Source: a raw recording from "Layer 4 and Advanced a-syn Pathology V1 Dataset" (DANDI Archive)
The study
Alpha-synuclein preformed fibrils, which seed Lewy-like aggregates, were injected into mouse primary visual cortex (V1). Neuronal calcium was then imaged in vivo to follow layer 4 activity 3-6 months after injection and, in another mouse line, activity at an advanced stage of pathology.

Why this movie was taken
It is one of many such recordings, not chosen for its content. It shows V1 of live Scnn1a-Cre:GCaMP8s mouse 1161, 3 months after injection; whether it got fibrils or was a control is not stated. The run is labelled DG, read as drifting gratings; stimulus times are not stored. Two-photon GCaMP8s, mainly in layer 4 excitatory neurons, brightens when they fire; it does not label aggregates. Left: fluorescence. Right: dF/F of the same field against each pixel's 30th percentile, 0% black to +74% white; fine speckle is noise, embossed edges are motion. The clip covers 0-59.6 s in 150 frames, each averaging 4 raw frames (10 Hz), about 0.4 s apart, so fast events are blurred. Frames were rigidly aligned and smoothed, with fixed contrast; bleaching is uncorrected. Scale is not recorded; the view may be rotated or mirrored.

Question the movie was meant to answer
Which cells, if any, change in fluorescence during the run, when, and are changes shared or independent across the field?

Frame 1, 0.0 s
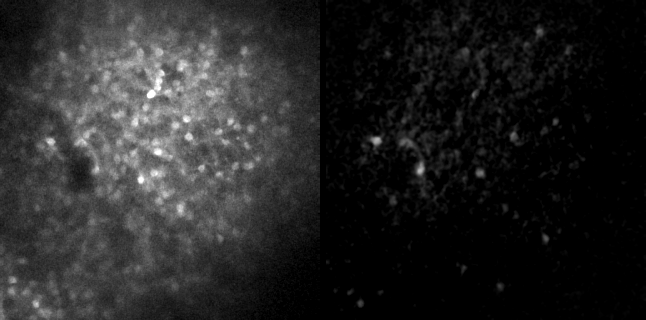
This is a sheet of mouse primary visual cortex, mainly layer 4 excitatory neurons: the cells that receive much of the thalamic visual input and pass it on to the upper layers. When one fires, calcium enters through voltage-gated channels, binds GCaMP8s and brightens the soma; the signal then fades as calcium is cleared. In healthy mouse V1, drifting gratings usually drive sparse, mixed subsets, because neighbouring neurons prefer different orientations. Locomotion and arousal can add field-wide changes. The run asks which pattern appears here. Fibril-seeded synuclein could alter it, but this mouse's treatment is unknown and aggregates are unlabelled.

At the start, only a small minority of neurons sit clearly above their own baseline. The strongest are a soma on one side of the dark gap, which is probably a blood vessel, and another on its opposite margin, with several weaker, scattered cells elsewhere. The curved streak along the vessel edge could be slight tissue movement or vessel dilation, so that second soma is less certain. Many somata bright in raw fluorescence, including the tight cluster, are nearly dark in dF/F: their brightness probably reflects indicator level or steady calcium, not a transient now. Activity therefore looks sparse, though one frame cannot link it to a grating.

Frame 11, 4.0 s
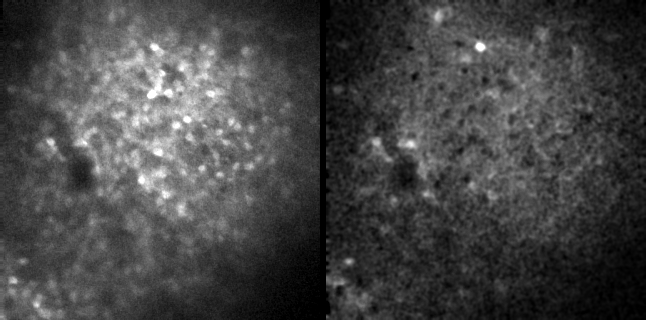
The local network moves from sparse, separate activity to a sudden field-wide rise at 4.0 s. Before that, individual neurons follow different time courses: the soma beside the vessel stays elevated, while a few distant somata rise together at 2.8-3.2 s, one near the lower corner and others across the vessel. The diffuse signal between somata rises at 0.4 s, sinks by 1.6 s, returns at 2.8 s and falls away again at 3.6 s, then leaps by about a fifth within 0.4 s at 4.0 s. These separate brief rises fit shared calcium in the neuropil, the mesh of dendrites and axons, perhaps driven by a grating or arousal.

However, at 4.0 s the tissue has probably also shifted in depth: the raw field softens, somata appear or fade together, and small dark spots replace some cells. The very bright upper soma could therefore be firing or newly in focus. The vessel-margin soma fades as a spot farther along the edge brightens, strengthening the earlier doubt about that signal.

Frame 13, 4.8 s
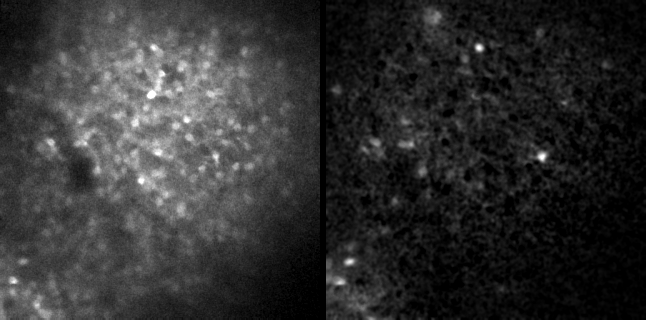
The shared rise falls back but does not end, while individual neurons stay active. Diffuse neuropil signal drops by 4.4 s and further by 4.8 s, losing about two thirds of its jump yet remaining above its level at 3.6 s. That speed fits brief synchronous input waning and calcium being cleared, but tissue returning through focus could also produce it.

One neuron goes the other way: a soma across the vessel, one of the distant cells already active at 2.8-3.2 s, returns at 4.4 s and becomes one of the strongest signals at 4.8 s. Its local rise against a falling background suggests its own renewed spiking, though small dark spots across the field and changing members of the tight cluster show that focus is still unstable. The very bright upper soma persists as the background falls, which favours real calcium elevation over a momentary focus effect; its slight dimming may be early decay. The lower-corner group also stays elevated, while a broader patch at 4.4 s fades quickly and cannot be called a cell response.

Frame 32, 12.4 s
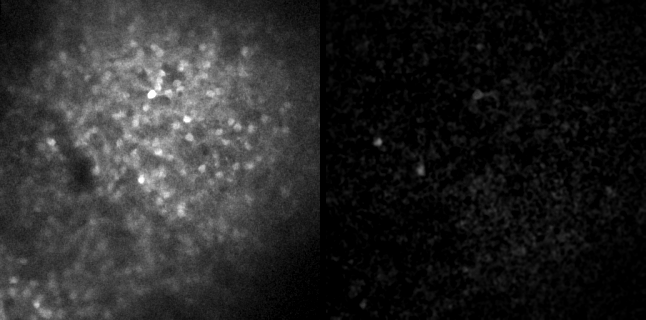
The local network stays broadly active for two more seconds, then drops into a lull broken by short shared rises. Neuropil recovers from 5.2 s and peaks at 6.4 s, about as high as at 4.0 s, before it collapses by 7.6 s. The upper soma fades to a weak signal by 6.0 s, supporting the earlier reading of a decaying calcium transient. The neuron across the vessel stays bright through 6.0 s, then drops out by 7.2 s, when different neurons stand out as neuropil falls, including a short row beside the vessel and a lower-corner soma. Somata and shared input are therefore partly uncoupled, as expected if neurons have different tuning, though no grating time can be assigned.

Neuropil rises again at 8.8 s with few strong somata, falls to or below baseline almost everywhere at 9.6-10.0 s, and flashes back by almost a fifth at 10.8 s before sinking again. Recovery after each fall argues against bleaching as the sole cause; waning synchronous input or a focus change could explain the lulls.

Two somata flanking the vessel stay elevated for most of this time, suggesting sustained firing or slow focus drift relative to their baselines. The faint outline at the tight cluster is probably motion.

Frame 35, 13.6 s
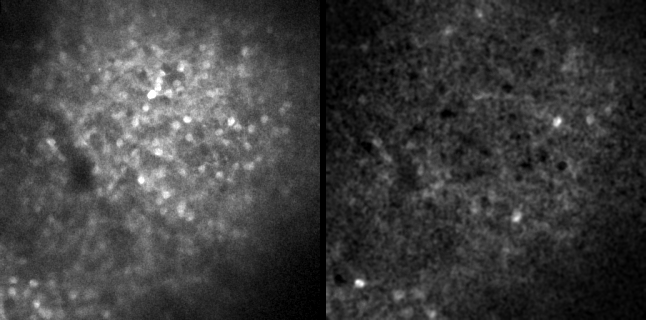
The local network leaves its lull for another field-wide rise, with a few neurons climbing well above it. Neuropil lifts slightly at 12.8 s, sharply by 13.2 s and a little more by 13.6 s. A lower-corner soma is strong by 13.2 s, while one across the vessel and another lower in the field keep brightening to 13.6 s. GCaMP8s rises within milliseconds of spikes in mouse V1 (PMC10060165), much faster than this, so the climb suggests continued spiking on shared input, though gradual entry into focus could look similar.

The rise again comes with small dark spots where somata were, and these persist from 13.2 to 13.6 s, so the tissue may have shifted in depth as at 4.0 s. The vessel-flanking somata fade into streaks with it, which weakens the earlier idea that they fire continuously. Shared rises have now come near 0.4, 2.8, 4.0, 6.4, 8.8, 10.8 and 13.6 s, too many and too uneven for one regular drive alone. A train about 4 s apart, at 2.8, 6.4, 10.8 and now 13.6 s, could be hidden among them, perhaps gratings, with arousal or movement adding the others.

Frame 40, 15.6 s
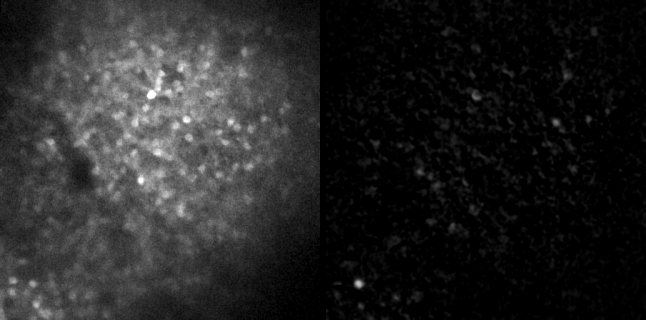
The shared rise lasts about two seconds and then collapses, while individual neurons drop out on their own schedules. Neuropil stays raised to 14.8 s, falls steeply by 15.2 s and is near or below baseline at 15.6 s, probably because synchronous input ended. The lower mid-field soma fades between 14.0 and 14.8 s, before that collapse, just as a few weaker somata nearer the vessel brighten. This turnover under steady neuropil argues for separate cell responses within a common drive.

The soma across the vessel peaks near 14.0 s and declines gradually, consistent with waning spiking and calcium clearance. The lower-corner soma outlasts the fall, so it probably keeps firing, though a local focus change is not excluded.

The dark spots persist with the neuropil and are lost against the black background afterwards. Earlier notes leaned on depth shift to explain them, but some could instead be quiet somata that fail to rise with the surrounding neuropil.

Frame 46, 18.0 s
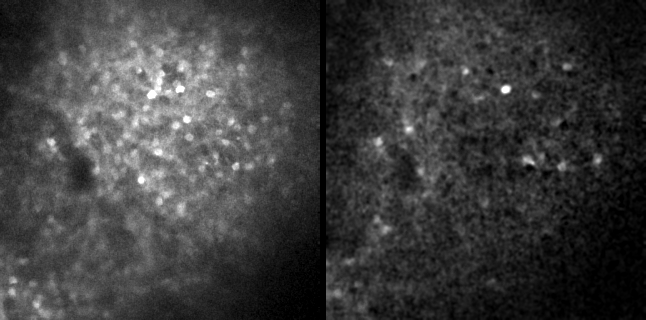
The local network passes through another lull and then enters a new shared rise, with a different set of neurons leading it. The lower-corner soma fades over about a second after 15.6 s, as expected if its spiking stops and calcium is cleared. Neuropil is near or below baseline at 16.4-16.8 s, lifts first in the upper field at 17.2 s, and spreads and strengthens by 18.0 s, most on the vessel side. A lone flash at 16.0 s is unusually even across the field, recruits few somata and vanishes by the next frame, so brief motion or a brightness fluctuation is as likely as input.

A soma beside the tight cluster stands out at 17.6 s and is the strongest by 18.0 s, in raw fluorescence too, far above its surroundings: probably a burst of spikes. Another near the vessel joins at 18.0 s. The distant row also brightens, but paired dark edges there suggest tissue shift.

The rise at 18.0 s fits the possible 4 s train through 2.8, 6.4, 10.8 and about 14 s, whereas those at 4.0, 8.8 and 16.0 s fall between its beats. A repeating drive, perhaps gratings, therefore remains possible but would explain only part of the shared signal.

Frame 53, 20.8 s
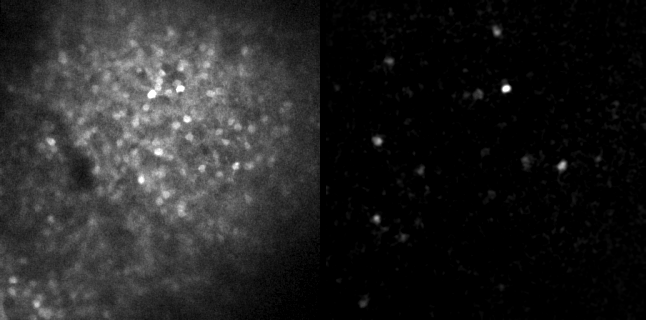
The local network sustains a small set of active neurons while shared neuropil input wavers and then collapses. Neuropil weakens from 18.0 to 18.8 s, rebounds broadly by 20.0 s, then drops to baseline or below by 20.8 s. The soma beside the tight cluster stays very bright throughout. GCaMP8s decays faster than this after brief firing, so repeated spiking is likely, although display saturation hides its exact time course.

Other neurons join separately: a soma at the upper edge and one below the vessel-side soma strengthen between 18.0 and 18.8 s, then outlast the neuropil while dimming. In the distant row, one soma stands out at 20.4 s as its neighbours fade, which favours real activity there over the tissue shift suspected earlier. Spots along the vessel margin split into streaks at 18.4 s, so motion probably contributes there.

The rebound at 20.0 s, only two seconds after the previous rise, falls midway in the possible 4 s train, so it points to a second source of shared input, such as fluctuating arousal, or to one uneven response.

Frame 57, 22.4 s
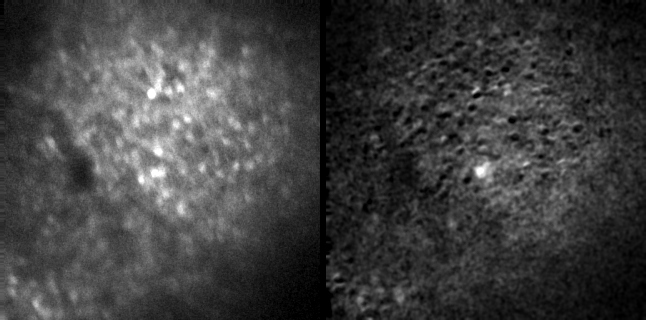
The active set turns over as one neuron takes over from another, and then tissue movement accompanies a new field-wide rise. A soma low in the middle of the field emerges at 21.2 s, strengthens by 21.6 s while neuropil falls, and is the strongest by 22.4 s, in raw fluorescence too. Its local climb fits its own continued spiking, although movement may enlarge it in the last frame. The soma beside the tight cluster stays bright to 21.6 s, then fades and deforms at 22.0 s, so waning calcium and displacement are mixed. The distant-row soma holds until 22.0 s.

At 22.4 s raw somata smear and many gain dark and bright sides, so the brain has probably moved, perhaps as the mouse moved. Here the dark spots are better explained by displaced somata than by the quiet cells suggested at 15.6 s. Movement again coinciding with raised neuropil favours arousal, or a focus artefact, over a purely visual drive.

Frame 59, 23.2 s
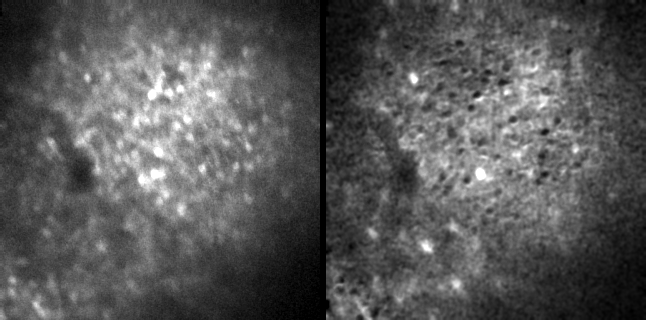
The local network builds a strong field-wide rise, and several neurons climb above it. Neuropil brightens clearly by 22.8 s and further by 23.2 s, when the field reaches its highest level so far, about a third above baseline. The dark vessel gap brightens by nearly the same fraction as the tissue around it; blood carries no GCaMP8s, so light from the gap is probably out-of-focus tissue, and it cannot separate calcium from a brightness change. The unevenness of the rise is better evidence: it ranges from about a quarter to over two fifths across the field, strongest in a patch across the vessel, which fits regional calcium in dendrites and axons, probably from shared input or arousal.

A soma near the upper end of the vessel and several across it appear at 22.8 s. The upper soma and the strongest one across the vessel brighten by 23.2 s, while others there change less, suggesting joint recruitment with cell-specific spiking. The low mid-field soma remains very bright, so its activity probably continues; a second spot beside it at 22.8 s fades, either a neighbour briefly firing or displacement.

Somata look rounder at 22.8 s, with weaker dark edges, yet neuropil is already higher. This weakens the focus-only explanation, although dark spots return at 23.2 s and movement-linked arousal remains possible.

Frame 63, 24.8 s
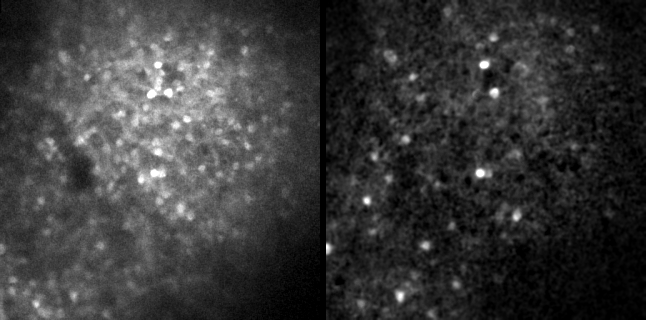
The local network holds its shared rise for about two seconds, with different neurons active within it, then loses about half of it in one step. Neuropil stays high through 24.0 s and remains raised at 24.4 s, yet the soma near the upper end of the vessel is already dimming by 24.0 s. A soma across the field peaks near 23.6 s. A lower mid-field neuron and another toward the lower corner then become strong at 24.0 s and outlast the peak of neuropil, consistent with their own spiking.

At 24.4 s somata smear into paired dark and bright streaks, the strongest distortion so far, so the brain probably moved while shared activity was high. The steep drop at 24.8 s comes as raw somata sharpen. Synchronous input probably waned, but tissue returning to focus may exaggerate the drop, and some neuropil signal remains above the earlier lulls. Two tight-cluster somata become bright beside a dark patch, so firing and refocusing cannot be separated there.

The persistently bright mid-field soma now has a distinct, dimmer neighbour. This favours two touching cells over the displacement suggested for the second spot at 22.8 s.

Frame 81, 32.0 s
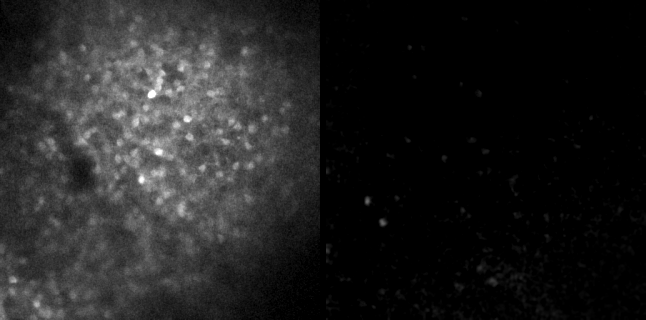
The local network swings through two more strong shared rises, each followed by a deep lull, while its active neurons drop out one by one. Neuropil fades by 25.6 s, then climbs by about a quarter at 26.4-26.8 s, second only to the rise at 23.2 s, and is gone by 27.6 s. It jumps again by over a quarter within 0.8 s at 29.2 s, stays raised to 30.0 s, and sinks to a second lull at 31.6-32.0 s. Dark spots or edges accompany both rises, so focus may add to them, but raw somata stay fairly sharp in the lulls, making withdrawn shared input more likely than defocus; a field-wide brightness fluctuation remains possible.

The mid-field soma wanes by 27.2 s, as does the right-hand soma of the tight cluster, consistent with spiking ending and calcium being cleared. The soma beside the cluster that led at 17.6-22.0 s becomes very bright again at 26.8-27.2 s, in raw fluorescence too, so probably a second burst from the same neuron.

One soma beside the vessel stays round throughout, which favours its own sustained activity. It dims and rebounds with the neuropil, so overlapping diffuse signal probably contributes. A partner below it is bright by 29.2 s and still faintly visible at 32.0 s.

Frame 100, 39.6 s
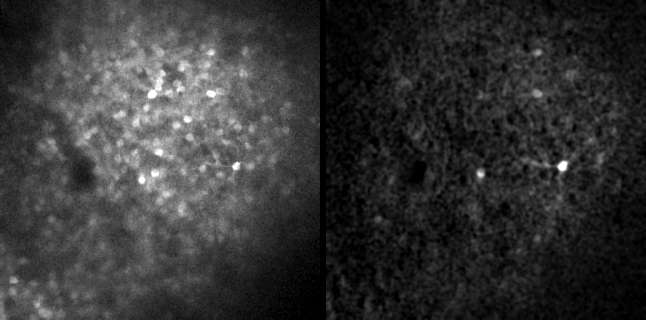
The local network swings between shared lulls and broad rises, and at 39.6 s one neuron probably fires a strong burst. Its soma, across the field from the vessel, is the distant-row cell that was active at 20.4-22.0 s. It now saturates the display while thin branches stand out around it, most likely dendrites in which action potentials spreading back from the soma, and perhaps synaptic input, raise calcium. The cell is already weakly bright at 38.8 s and the field stays fairly sharp, so real activity fits better than focus drift. The mid-field soma that dominated at 21.6-26 s also brightens strongly again.

Neuropil rises at 34.4-35.2 s, with a short row beside the vessel joining in, but dark spots again suggest a depth shift. At 35.6 s, as it falls, the soma across the vessel that was strong at 4.8 s flares once more. Neuropil nearly vanishes at 38.0-38.4 s, when one upper soma shines alone, showing that a cell can be active without shared drive. By 39.6 s neuropil rebounds.

The upper vessel-side soma drops out by 34.4 s as its lower partner rebrightens, then fades. Their separate time courses support independent activity.

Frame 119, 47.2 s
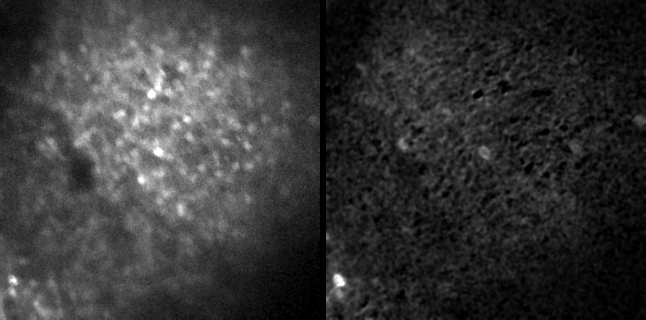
The local network passes activity from one set of neurons to another, falls into a deep shared lull, then starts a new rise. The bursting neuron stays saturated at 40.8 s and fades over several seconds. GCaMP8s decays faster than that after brief firing, so its spiking probably tapers off. Its dendrites stop standing out as neuropil climbs. Neuropil peaks twice, at 41.2 and 42.8 s. The climb at 40.8 s begins while somata are fairly sharp, but at 41.6 s they gain paired dark and bright edges, and at 42.0-42.4 s the field softens with many dark spots. Shared input and tissue movement are therefore mixed here too.

A lower-corner soma becomes very bright from 41.6 s. By 43.2 s a neighbour has joined it and two somata nearer the vessel are strong, also in raw fluorescence, although neuropil has dropped from its peak. By 44.8 s neuropil is below baseline nearly everywhere, yet several of these cells remain visible, dimmer, as expected if their calcium is clearing more slowly than shared input is lost.

At 47.2 s neuropil returns as somata smear and gain dark edges, again linking movement, perhaps arousal, to a rise. The second cell of the lower-corner pair rebrightens strongly, probably renewed firing; the mid-field ring is more likely displacement.

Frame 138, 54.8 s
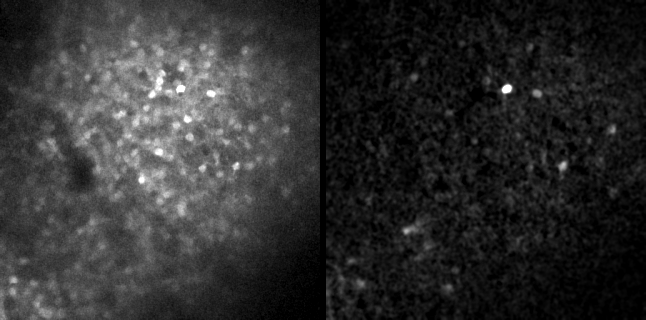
The local network goes through two shared lulls with a broad rise between them, then recruits a few neurons strongly on only modest shared input. Neuropil collapses by 48.4 s as somata sharpen. The lower-corner soma outlasts it and dims by 49.6 s, probably as spiking wanes and calcium clears. The mid-field ring persists as a weak, filled spot at 48.4 s, so some real calcium elevation probably accompanied the displacement I favoured earlier.

Neuropil returns at 49.6-51.2 s with little sign of movement, and separate somata join, including a pair across the field from the vessel, whose outer cell is the neuron that burst at 39.6 s. Most fade by 53.6 s. That outer cell and a patch below the vessel then rebrighten at 54.8 s, so at least this neuron is recruited again.

Meanwhile the soma beside the tight cluster that led at 17.6-22.0 s and returned at 27.2 s goes from inconspicuous to saturated within 1.2 s, in raw fluorescence too, with a dimmer neighbour: probably another spike burst. Repeated strong responses from one neuron suggest it prefers a recurring input, though no stimulus can be named. Modest neuropil and fairly sharp focus at 54.8 s favour cell-specific drive over refocusing.

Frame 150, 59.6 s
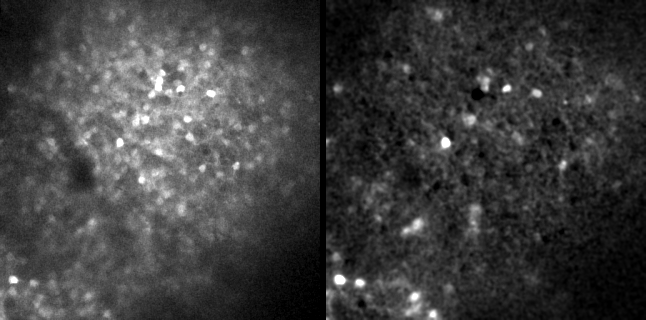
The local network drops from a brief shared rise into a deep lull, then ends the run in another broad rise led by a mid-field neuron. Neuropil peaks near 55.6 s and is below baseline almost everywhere by 56.4-56.8 s, yet the soma beside the tight cluster and a cluster member remain bright. That member fades after 58.0 s and only partly recovers at the end, while its partner persists, so the two probably spike independently. Smeared somata at 57.2 s point to movement.

By 58.0 s, with neuropil still low, a lower-corner soma and the patch below the vessel are already strong; the corner cell is the one that fired at 13.2-15.6 s. A mid-field soma starts weakly and climbs to saturation by 59.6 s, in raw fluorescence too, suggesting continued spiking. It is not new to the run: it was a member of the short row beside the vessel at 34.0-34.8 s. More lower-corner cells join as neuropil rises, including the one that was strong at 47.2 s, with some dark edges there.

The dark spot beside the cluster stays put even when focus is sharp, so a quieter cell or slow depth drift fits better than momentary displacement.

Overall, this network combines shared, uneven swings with cell-specific activity in which several neurons return. No single rise can be assigned to a grating, and nothing here reports synuclein.

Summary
Layer 4 excitatory neurons relay thalamic visual input. When they fire, calcium entry brightens GCaMP8s in their somata, while the neuropil signal reports pooled calcium in dendrites and axons. Over the minute, this network alternated between shared rises and lulls, with small, changing sets of neurons active on top.

Broad rises came every few seconds. The largest were near 23.2 s (about a third above baseline) and 26.8 s (about a quarter); others peaked near 4.0, 6.4, 13.6, 18.0, 20.0, 29.2, 41.2, 42.8, 50-51 and 59.2 s, with smaller ones between. Deep lulls came near 10.0, 16.8, 28.4, 32.0, 38.4, 44.8 and 56.8 s, with recovery after each, so bleaching cannot explain them.

Individual neurons led in turn, and several returned: one beside the tight cluster (17.6-22.0, 27.2 and from 54.8 s), a mid-field cell (21.2-27.2 and 39.6 s), a distant-row cell with visible processes (20.4-22.0 and 39.6-43 s) and another mid-field cell (34.4 and 59.6 s). Many signals lasted seconds, probably reflecting repeated spiking. Tissue movement accompanied some rises, clearly at 22.4, 24.4, 41.6 and 47.2 s, so calcium and displacement are partly mixed.

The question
The movie answers this partly. Individual neurons clearly change, on separate schedules: 21.6, 39.6, 54.8 and 59.6 s show single somata far above their surroundings, in raw fluorescence too. At 38.4 s one soma is bright while neuropil nearly vanishes, so cell activity can be independent of the shared signal. Shared change is also clear, but its biological share is less certain: most swings are nearly proportional everywhere, even in the vessel gap, so out-of-focus light or a brightness change may contribute. Their regional unevenness, for example at 18.0 and 23.2 s, favours real neuropil calcium. Without stimulus times, locomotion or treatment, no single rise can be assigned to a grating, arousal or synuclein.

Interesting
1. A weak 4 s rhythm runs through the field signal, explaining about a tenth of its variance. Four other runs labelled DG, one from this mouse, show it at similar points in the frame count; a later spontaneous run of this mouse does not. Part of the shared signal is therefore probably locked to gratings, while off-beat rises, such as 4.0, 16.0 and 20.0 s, need another source, perhaps arousal. Confidence is moderate. Test with stored stimulus times, running, pupil size and a calcium-insensitive fluorophore.

2. One chronically bright cluster soma stays near the display ceiling for about 44 s, then dims, leaving a dark dF/F spot while neighbours shine. Its tonic firing may have fallen, or it drifted out of the plane. Confidence in the dimming is high, in the cause low. Volumetric imaging with a calcium-independent red marker would separate these.

3. Lower-corner neurons are recruited repeatedly, but mostly different cells at different times: one at 13.2-15.6 and 58-59.6 s, another at 43.2, 47.2 and 59.2 s, others at 2.4-9.2, 24.0 and 41.6-43 s. Recurrence of single cells is well supported; shared tuning is not shown. Test by tracking each cell across timed gratings and computing noise correlations after motion and neuropil correction.

